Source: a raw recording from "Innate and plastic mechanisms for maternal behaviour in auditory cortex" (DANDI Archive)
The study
Virgin female mice can learn to retrieve isolated pups while co-housed with a mother and litter. The authors imaged calcium in excitatory or inhibitory neurons of auditory cortex while playing pure tones, pup calls and calls morphed in tempo, to ask how much of the cortex's sensitivity to pup calls is innate and how experience and oxytocin shape it.

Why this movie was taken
It is one of many recordings across mice, stages and sounds, not chosen for its content, so it may be uneventful. Mouse NV41 (listed as C57BL/6), a co-housed virgin tested for retrieval every 12 hours, was imaged in vivo when she had just begun to retrieve. Pure tones in half-octave steps were played; their times are not stored. One grey two-photon panel shows a calcium indicator (type not recorded) in inhibitory neurons; a cell brightens as calcium rises with firing. The clip runs 0 to 58.62 s, 230 frames about 0.26 s apart, from raw frames 311-544 of 1450. A 5-frame running mean (1.3 s) blurs fast changes; 1.1 px smoothing, fixed contrast, enlarged 1.5-fold. Motion and bleaching are uncorrected; fine flickering grain is photon noise. Scale unknown; the picture may be rotated or mirrored.

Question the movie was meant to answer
Do inhibitory neurons in auditory cortex change in brightness during a period of tone playback, and if so which cells and when?

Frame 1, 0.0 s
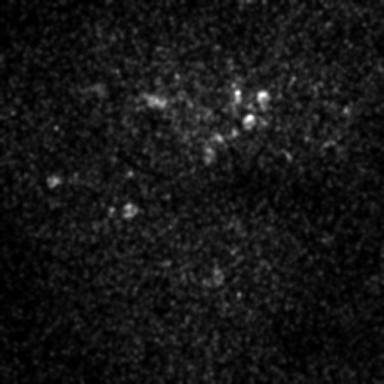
A sparse set of inhibitory neurons in the auditory cortex of an awake or anaesthetised mouse (the state is not given) is resting or firing at some unknown level, and a single frame cannot say which. Cortical interneurons are a minority, in mouse cortex roughly a fifth or less of neurons, which fits the dozen or so somata and fragments standing out from a dim background of unresolved neurites and unlabelled excitatory cells. In other work, tones reach these cells through thalamic and local excitatory input; spikes then open voltage-gated calcium channels, the indicator binds calcium and brightens, and the released GABA restrains pyramidal cells, shaping their tuning and timing. This female has just begun retrieving pups, a stage when oxytocin and experience may be changing that inhibition, and the tones test which interneurons respond.

Two neighbouring somata and a small elongated profile beside them are brightest, a loose chain of dimmer cells or processes lies next to them, and a separate cell looks mottled with a darker middle, probably because its nucleus excludes indicator. Bright cells may hold more calcium, or simply more indicator or a better focal position. Only brightening and decay over the coming seconds would show activity, and without tone times it cannot be tied to a sound.

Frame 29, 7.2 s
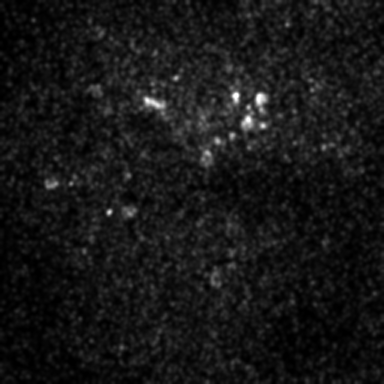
Several interneurons change brightness in the first seconds, not only the two brightest, and the sharpest change is in the isolated soma beyond the mottled cell. It rises from about 1.8 s, more than doubles by 2.6 s and then declines over about three seconds, a fast rise and slow fall as calcium entry and clearance would give. The diffuse background, probably unresolved neurites, rises about 4% near 2.3 s and again from 6.9 s. Similar rises recur every 5.1 s in other tone recordings of this study, so both may be tone-driven.

The lower soma of the bright pair dims until 2.0 s, recovers by 3.6 s, peaks near 5.9 s and weakens by 7.2 s, while its upper neighbour is brightest around 4.9–5.9 s. Focus drift is a real rival for all these cells: the tissue slides sideways after about 5.6 s, the lower soma changes outline, and the spots beside it and beside the mottled cell wax and wane.

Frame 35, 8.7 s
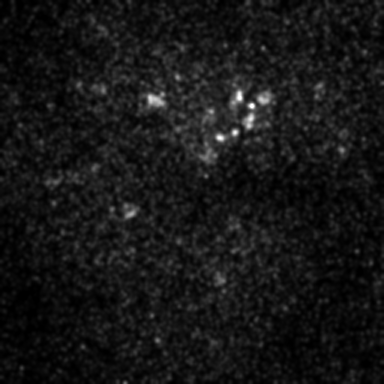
The tissue most likely moved slightly through the focal plane, so these changes say little about the firing of single interneurons. Between 7.2 and 8.7 s the cells shift the same way, by about a fifth of a soma's width, and change shape as well as brightness. The upper soma of the bright pair goes from a compact blob to a paler, mottled disc, as if cut through its indicator-poor nucleus. The isolated elongated profile becomes shorter and broader, the isolated soma beyond the mottled cell fades to a faint arc, and the spots beside the lower soma and the mottled cell fade. Meanwhile a spot between the paired somata and two in the chain sharpen, probably neurites or cell edges entering focus.

Calcium entry would brighten a cell without redrawing its outline. The diffuse background, however, is at its brief peak near 7.4 s and subsides by 8.2 s. Because it averages many unresolved neurites it depends less on exact depth, and it may carry a tone response that single cells do not show here.

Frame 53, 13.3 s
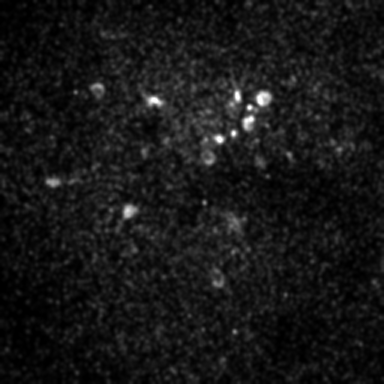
The tissue reaches a distinctly different depth around 10 s and then drifts back, so most of this brightening need not be firing. At 9–11 s the chain swellings, the elongated profile, the dim soma below the bright pair and a small profile on its far side are all strong, while the lower soma, the isolated soma beyond the mottled cell and the spots beside the lower soma and the mottled cell nearly vanish. All the cells are also displaced sideways by about a fifth of a soma's width. Opposite changes at separated sites, together with a shift, fit a change of plane.

Between 11.8 and 13.3 s the return brings cell bodies back: three faint cells become rings around indicator-poor nuclei, the mottled cell becomes compact, and the isolated soma re-emerges with a thin process. The lower soma returns as well. The upper soma fills into a bright disc by 11.0 s and stays so, and a sustained calcium rise there cannot be excluded. Two chain spots are briefly joined by a thin bridge near 11.0 s, so they are probably swellings on one neurite.

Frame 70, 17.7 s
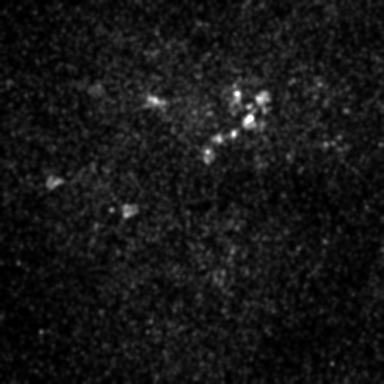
The interneurons are probably still being carried through the focal plane, and the upper soma of the bright pair gives the only modest candidate for real activity. That soma keeps its round outline while brightening from 13.3 to 14.1 s, as calcium entry during a spike burst would produce. By 15.4–16.1 s, though, it has narrowed, and by 17.7 s it is dim and mottled, so its fall cannot be read as calcium clearance.

Its lower neighbour does the reverse, fading to a smear at 14.8–15.4 s and returning as a compact bright body by 16.9 s. The same opposition appeared around 11 s, which favours two cells at different depths over inhibition of one by the other. The small elongated profile beside them is brightest near 15.6 s, out of step with both. Elsewhere, the ringed somata blur or fade, and the isolated soma beyond the mottled cell loses its thin process as its body broadens, as if the plane moved from neurite to soma. No change is clearly tone-evoked.

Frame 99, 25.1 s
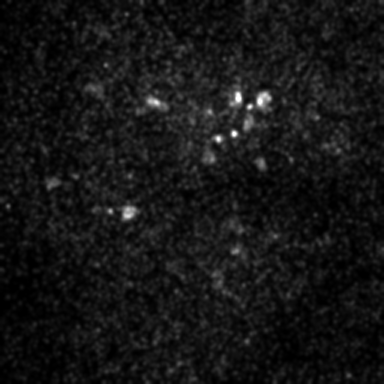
The interneurons are probably still being carried through the focal plane, and none shows a clean calcium transient. The chain of neurite swellings nearly vanishes at 18.9–20.2 s and is crisp again by 23.8–25.1 s. The isolated elongated profile thins to a streak at 18.9 s and shortens to a blob by 23.8 s, and a soma below the bright pair emerges faintly at 22.5 s and more clearly at 25.1 s. Firing would not redraw shapes this way.

The bright pair blurs together at 22.5 s, during a quick sideways slide, and recovers together at 23.8 s, so their opposition is not constant. The diffuse background rises about 4% at 22.8 s, a multiple of about 5.1 s after the rises at 2.3 and 7.4 s, as a repeated tone could produce, although this slide makes the rise less certain.

The mottled cell dims until about 21 s and is bright at 25.1 s, but the spot beside it was strongest at 20.0 s, when the soma was weak, so a plane passing from neurite to soma explains it at least as well.

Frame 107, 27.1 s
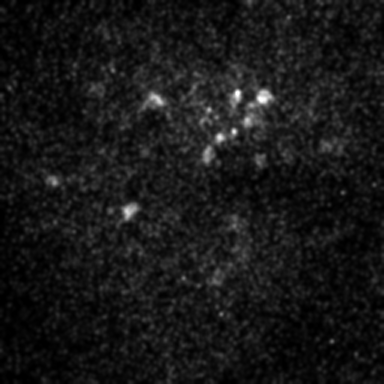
The interneurons are probably still moving through the focal plane, and again no cell shows a clean rise and decay of calcium. The clearest case is the isolated elongated profile. It fades from a slanted streak to a dim bar by 26.1–26.4 s, then returns by 27.1 s as a bent shape with two arms, as if the plane had reached a branch point or a soma where two neurites leave. Calcium entry alone would not add an arm.

The lower soma of the bright pair gains a compact bright core around 26.1–26.4 s and softens by 27.1 s. A brief burst is possible, but the spot between the pair fades over the same second and the soma's outline changes too. The upper soma stays bright with no clear onset.

The mottled cell dims slightly near 25.9 s and returns with a slanted outline while its neighbouring spot nearly disappears, which weakens it further as a candidate for activity. No change can be tied to a tone.

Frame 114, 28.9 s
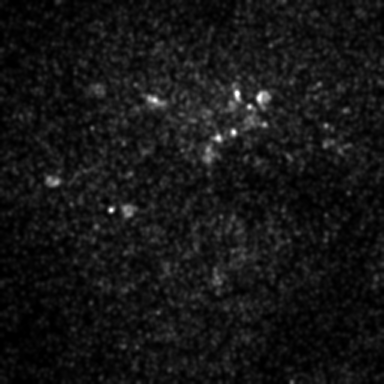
A brief rise spreads through much of the labelled tissue, probably calcium in many neurites at once. The diffuse background climbs to a peak near 27.7 s, by roughly a tenth or more where tissue is brightest and far less in the dark margins, and has gone by 28.9 s. It falls about 5 s after the rise at 22.8 s, the spacing seen in other tone recordings of this study, so a tone probably drove it.

The mottled cell fills into its brightest, roundest form so far at 27.8 s and is patchy after 28.4 s, and the spot beside the lower soma brightens about fivefold by 28.2 s without changing place. Both could be responding. Movement remains a rival: the lower soma spreads into haze, the dim soma below it disappears, the spot between the pair sharpens, and the elongated profile loses its second arm and is a straight streak again by 28.2 s.

The spot beside the mottled cell grows through 28.9 s as that soma fades, which suits a thin process coming into focus.

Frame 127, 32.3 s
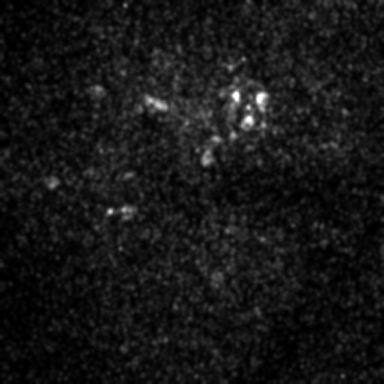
The cluster around the bright pair brightens together, although the focal plane is still moving. The lower soma goes from pale haze at 28.9 s to a faint, recognisable body by 29.9–30.7 s, then brightens steeply from 31.2 s in the same place. The upper soma and the small elongated profile also intensify, and faint curved processes appear around them. Calcium entry during shared local excitation could raise neighbouring cells together while distant somata change little.

Refocusing remains a strong rival: the upper soma narrows from a round disc to a slanted body, and the nearby neurite swellings fade as the lower soma strengthens. The diffuse background starts a new rise only at about 32 s, close to 5 s after its last one, so the lower soma is already climbing before the probable tone, which argues against a response to it.

The spot beside the mottled cell dims until about 31.5 s and then largely returns while that soma stays patchy, so the two do not share a calcium signal here.

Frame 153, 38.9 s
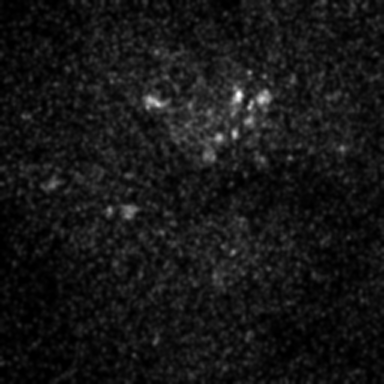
The isolated soma beyond the mottled cell gives a plausible calcium response as the diffuse background rises again. The background peaks near 33.0 s, about 7% up, some 5.3 s after the rise at 27.7 s and close to the spacing in other tone recordings of this study. The isolated soma doubles between 32.3 and 33.5 s, slightly later than the background, then falls by nearly half over about a second, as calcium entry and clearance would produce. Its outline slants as it fades, and a smaller rise follows near 37 s, so focus remains a rival.

The bright pair looks more like refocusing. The lower soma stretches and weakens by 35.6 s, is compact and strong at 36.6–37.9 s, then is a faint smear at 38.9 s. The elongated profile is bent at 35.6 and 38.9 s but a straight streak at 36.6–37.9 s. The whole field also slides quickly sideways after 37.9 s, when the lower soma collapses and the upper pales, so tissue moving between planes explains that loss.

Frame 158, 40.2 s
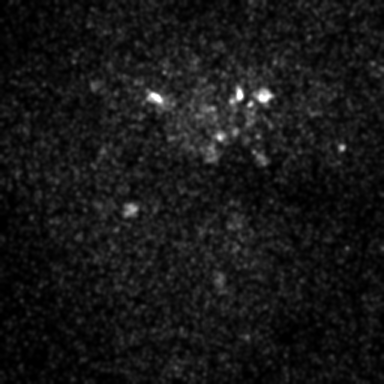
The interneurons have been carried back to nearly the plane seen around 10 s, so the brightest changes are not clean calcium responses. The same set of structures returns: the chain swelling, the dim soma below the bright pair, a compact elongated profile and a small bright profile beyond the pair. The same set is lost: the lower soma stays faint, and the isolated soma beyond the mottled cell and the spot beside the mottled cell fade out. The sideways displacement of the tissue matches too. Firing would hardly restore so exact a view thirty seconds later.

The upper soma turns from a mottled disc into a ring around a darker centre by 39.7–39.9 s, then fills in brightly by 40.2 s. A plane sliding from the indicator-poor nucleus into the cytoplasm above or below it would do this, although calcium entry could add to the final brightening.

The isolated soma's disappearance with this shift also shows how strongly depth alone can dim it, which weakens its earlier fade as calcium clearance.

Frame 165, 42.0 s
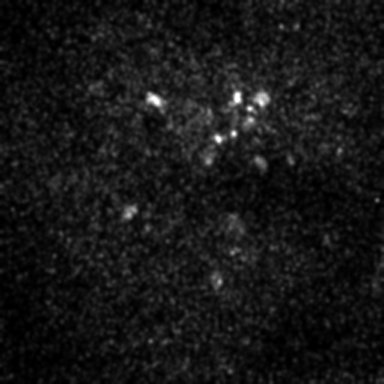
The interneurons are probably leaving the plane that resembles the one at 10 s, trading the bright upper soma for nearby neurites. That soma stays filled and bright until 41.0 s, then pales to a mottled disc by 42.0 s, reversing its earlier filling as if the plane had slid back into the indicator-poor nucleus. A falling calcium level could contribute, but would not by itself redraw the cell's texture.

Over the same second, the chain swellings sharpen: one has a short tail at 41.0 s, and two compact spots stand joined by a faint bridge by 41.5 s. This again supports varicosities on one neurite. Local calcium entry could brighten them, yet the spot between the paired somata sharpens too and the lower soma faintly returns by 42.0 s, as the whole field slides sideways, so refocusing is likelier.

The small profile beyond the pair changes from a compact spot to a short slanted streak and fades, while the isolated soma beyond the mottled cell remains absent. No cell gives a clean rise and decay at fixed shape, and no change can be tied to a tone.

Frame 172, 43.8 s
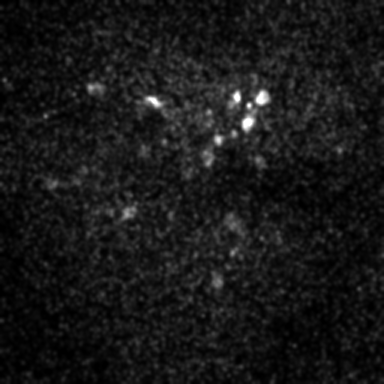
The lower soma of the bright pair gives a strong rise, but the interneurons are probably still moving through the focal plane. It is a pale patch at 42.0 s, becomes a slanted body by 43.0 s, then brightens steadily into a compact oval by 43.8 s. Calcium entry during a burst could contribute, especially over the last half second, but the change in outline comes first.

The surrounding tissue changes along with it. The upper soma turns from a mottled disc into a more solid body, the elongated profile thins into a longer streak, and the neurite swellings and the dim soma below the pair fade. Beyond the mottled cell, the isolated soma and a thin process from it emerge faintly from about 43.0 s, after being absent since about 40 s. These are the structures gained and lost as the tissue drifted back from the similar plane at 10 s, so depth explains them better than a shared burst.

The diffuse background begins to climb from about 43 s, which may add some true calcium to the final brightening, but no tone can be assigned to the soma.

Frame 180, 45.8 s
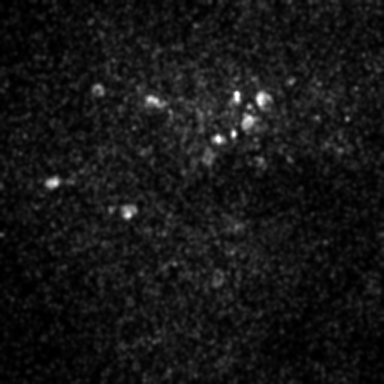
The largest diffuse rise of the clip so far passes through the tissue, while the isolated soma beyond the mottled cell brightens more slowly. The background peaks at about 44.3 s, roughly 15% up where the tissue is brightest and only a few per cent in the dark margins, and subsides by 45.8 s. Shared calcium entry in many neurites would do this, although the rise comes about a second later than the 5 s spacing of the earlier ones would predict, so it may be spontaneous.

The isolated soma goes from a faint smear at 43.8 s to a compact bright body by 45.1–45.8 s, with a short process alongside. Calcium entry could contribute, but the mottled cell also becomes compact, the spot beside it reappears, and two somata elsewhere sharpen into rings around darker centres, which a change of depth explains better.

The lower soma of the bright pair stays strong until about 44.8 s and pales by 45.8 s, but it also broadens and the neighbouring swellings sharpen, so this is not the fixed-outline decay that would support a burst.

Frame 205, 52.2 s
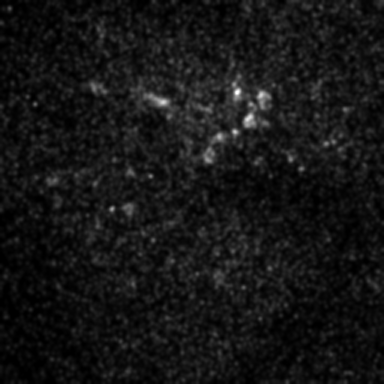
The interneurons are probably drifting to a different depth, so most now show paler, partial sections. The isolated soma beyond the mottled cell stays bright and compact to about 49.1 s, halves by 50.2 s and is nearly gone by 52.2 s, a fall slow enough for calcium clearance. The whole field slides sideways between 48.1 and 49.2 s, however, just before the fall begins, so movement could account for it. The mottled cell had already lost its bright core by 47.9 s, while the spot beside it strengthens until about 51 s.

Elsewhere the structural changes favour depth. The upper soma breaks into mottled patches, the small elongated profile gains a thin process and splits into spots, and the chain swellings dim while the cell at their end shows a ring around a darker centre. The lower soma brightens by 46.8 s, fades by 51.2 s and partly returns.

The diffuse background rises only slightly, by about 3% near 48.1 s, and no interneuron gives a matching transient, so any tone response here is weak.

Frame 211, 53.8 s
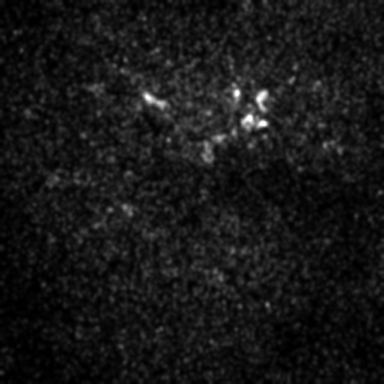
Calcium probably rises briefly in many neurites at once, and the cluster around the bright pair brightens with it. The diffuse background climbs from about 52.5 s to a peak at 53.5 s, roughly a tenth up where tissue is brightest and barely in the dark margins. Faint processes become traceable across the field, including one curving from the elongated profile toward the chain and a slanted one beside the mottled cell. The rise comes about 5.4 s after the last, close to the spacing in other tone recordings of this study, so a tone is the likeliest cause.

The spot beside the lower soma leads the cluster: within less than a second it brightens about threefold, intense by 53.2 s, without changing place. The lower soma, which had paled, strengthens at 53.5–53.8 s as the upper soma brightens too, while the small elongated profile stays comparatively steady.

Movement still shapes part of this. The upper soma changes from a mottled disc to a crescent, and the swelling nearest the pair fades, so the spot could also have been carried into focus.

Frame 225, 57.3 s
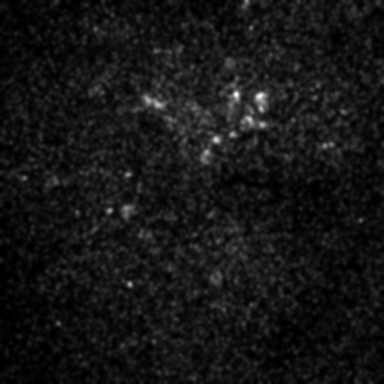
The bright event around the lower soma ends too abruptly for ordinary calcium clearance, so a brief movement probably carried much of it. The spot beside that soma stays level from about 53.2 to 54.3 s and then halves within half a second. The lower soma peaks at 54.0–54.3 s and drops by 55.0 s in nearly the same place before becoming patchy. A flat top about as long as the running mean, with steep sides, is what one or two bright raw frames would leave, and the soma's main bright frame follows the spot's by about a quarter of a second, as if the plane swept through both. A very fast calcium transient is less likely but not excluded.

The upper soma does not share the drop: it stays a bright crescent to 55.5 s, then gradually rounds up. The diffuse background has also subsided, by about 55 s, more gradually than the spot.

Elsewhere, the mottled cell fills out into a round body, the cell ending the chain shows a clearer ring, and a thin process appears in the tissue beyond the pair around 56.1–56.8 s. By 57.3 s the chain swellings are crisp again, so refocusing continues.

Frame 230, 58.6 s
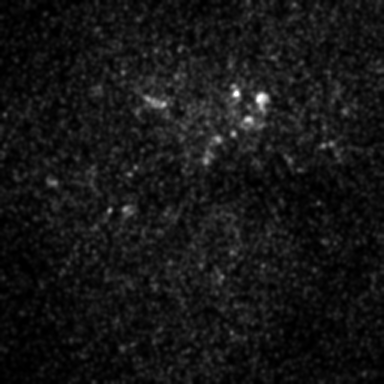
The interneurons probably end the clip still shifting in depth, with the upper soma of the bright pair as the last modest candidate for firing. That soma brightens from 57.3 to about 57.9 s and stays bright, as a burst of calcium entry could produce. It also fills into a round body with a short tail, so the plane may simply have reached more of its cytoplasm and a neurite leaving it.

Its neighbours change in ways that favour movement. The lower soma becomes a small arc as the spot beside it fades, the chain swellings dim, and the elongated profile curves by 58.1 s, then straightens somewhat. The mottled cell flattens, and the thin process beyond the pair shows again. The isolated soma beyond the mottled cell re-emerges at 58.4–58.6 s, too late to show any decay. The diffuse background stays almost flat.

Over the whole clip, brightness changes in many interneurons, but no single cell separates firing from movement. The brief diffuse rises, several of them spaced near 5 s, are the better evidence of activity, probably evoked by tones.

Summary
Inhibitory neurons of auditory cortex release GABA onto other neurons, including pyramidal cells, and so shape tuning and timing. In other work, sound drives them through thalamic and local excitation, and their spikes admit the calcium that the indicator reports. Here two processes overlap for 58.6 s. First, the tissue moves: cells slide together by up to about a third of a soma's width while outlines change, and nearly the same view, with the lower soma of the bright pair and the isolated soma beyond the mottled cell almost absent, appears around 10 s and again at 40–41 s. Axial shifts of a few microns are common in awake mice and mimic activity in small structures (PMC7318612). Second, the diffuse background between cells rises briefly across the field, most clearly at 27.7, 33.0, 44.3 and 53.5 s. These rises reach about 9–15% where tissue is brightest and at most about 5% in the dark margins, so they are probably calcium in many unresolved neurites rather than a change in illumination.

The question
The movie answers this partly. At the level of the tissue, yes, probably: smaller rises at 2.3, 7.4, 22.8 and 48.1 s join three of the large ones on a rhythm of about 5.1 s. Three other tone recordings, one from this mouse and two from another, rise at the same point of the same cycle, and in the other mouse the rises are much larger. Background movement was not locked to this rhythm. A sound every 5.1 s is therefore the likeliest cause, though the schedule is inferred, about four cycles give no clear rise, and the large rise at 44.3 s is about a second late.

At the level of single cells, no. Labelled interneurons do change brightness: the isolated soma peaks near 2.6, 33.5 and 48.9 s, the mottled cell at 27.8 s, and the lower soma varies most often. The spot beside the lower soma brightens near 2.8, 7.3, 28.2, 33 and 53.8 s, close to the inferred sounds. But no cell follows the rhythm reliably once many structures are compared, movement explains many of the changes, and the core of the upper soma often reaches the display's ceiling, which hides part of its range.

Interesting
1. The diffuse signal reports probable tone responses better than the cell bodies. In mouse visual cortex, too, neuropil responses are more reliable than those of neighbouring somata (PMC5519560). Confidence is moderate. Recorded tone times, and a test of whether the missing cycles are frequencies these neurites ignore, would settle it.

2. The isolated soma and the spot beside the lower soma brighten after several of the inferred sounds. They may be tone-responsive, but confidence is low: the soma also vanishes when depth changes, and most of the spot's largest event, at 53.8 s, lies in one or two raw frames, as a quick displacement would give. Imaging several depths with a calcium-insensitive red marker would test it.

3. The isolated elongated profile changes between streak, bent and compact forms and takes the same compact form in the similar views at 10 and 40–41 s, as a slender, branched interneuron cut at different depths would. A bipolar type such as a VIP cell is possible, with low confidence; in auditory cortex VIP cells mainly contact somatostatin interneurons (PMC6751373). Reconstruction and staining for VIP, somatostatin and parvalbumin would identify it.

4. The chain swellings, sometimes bridged (11.0 and 41.5 s), may be varicosities on one neurite. This is moderately likely; a depth stack would test it.

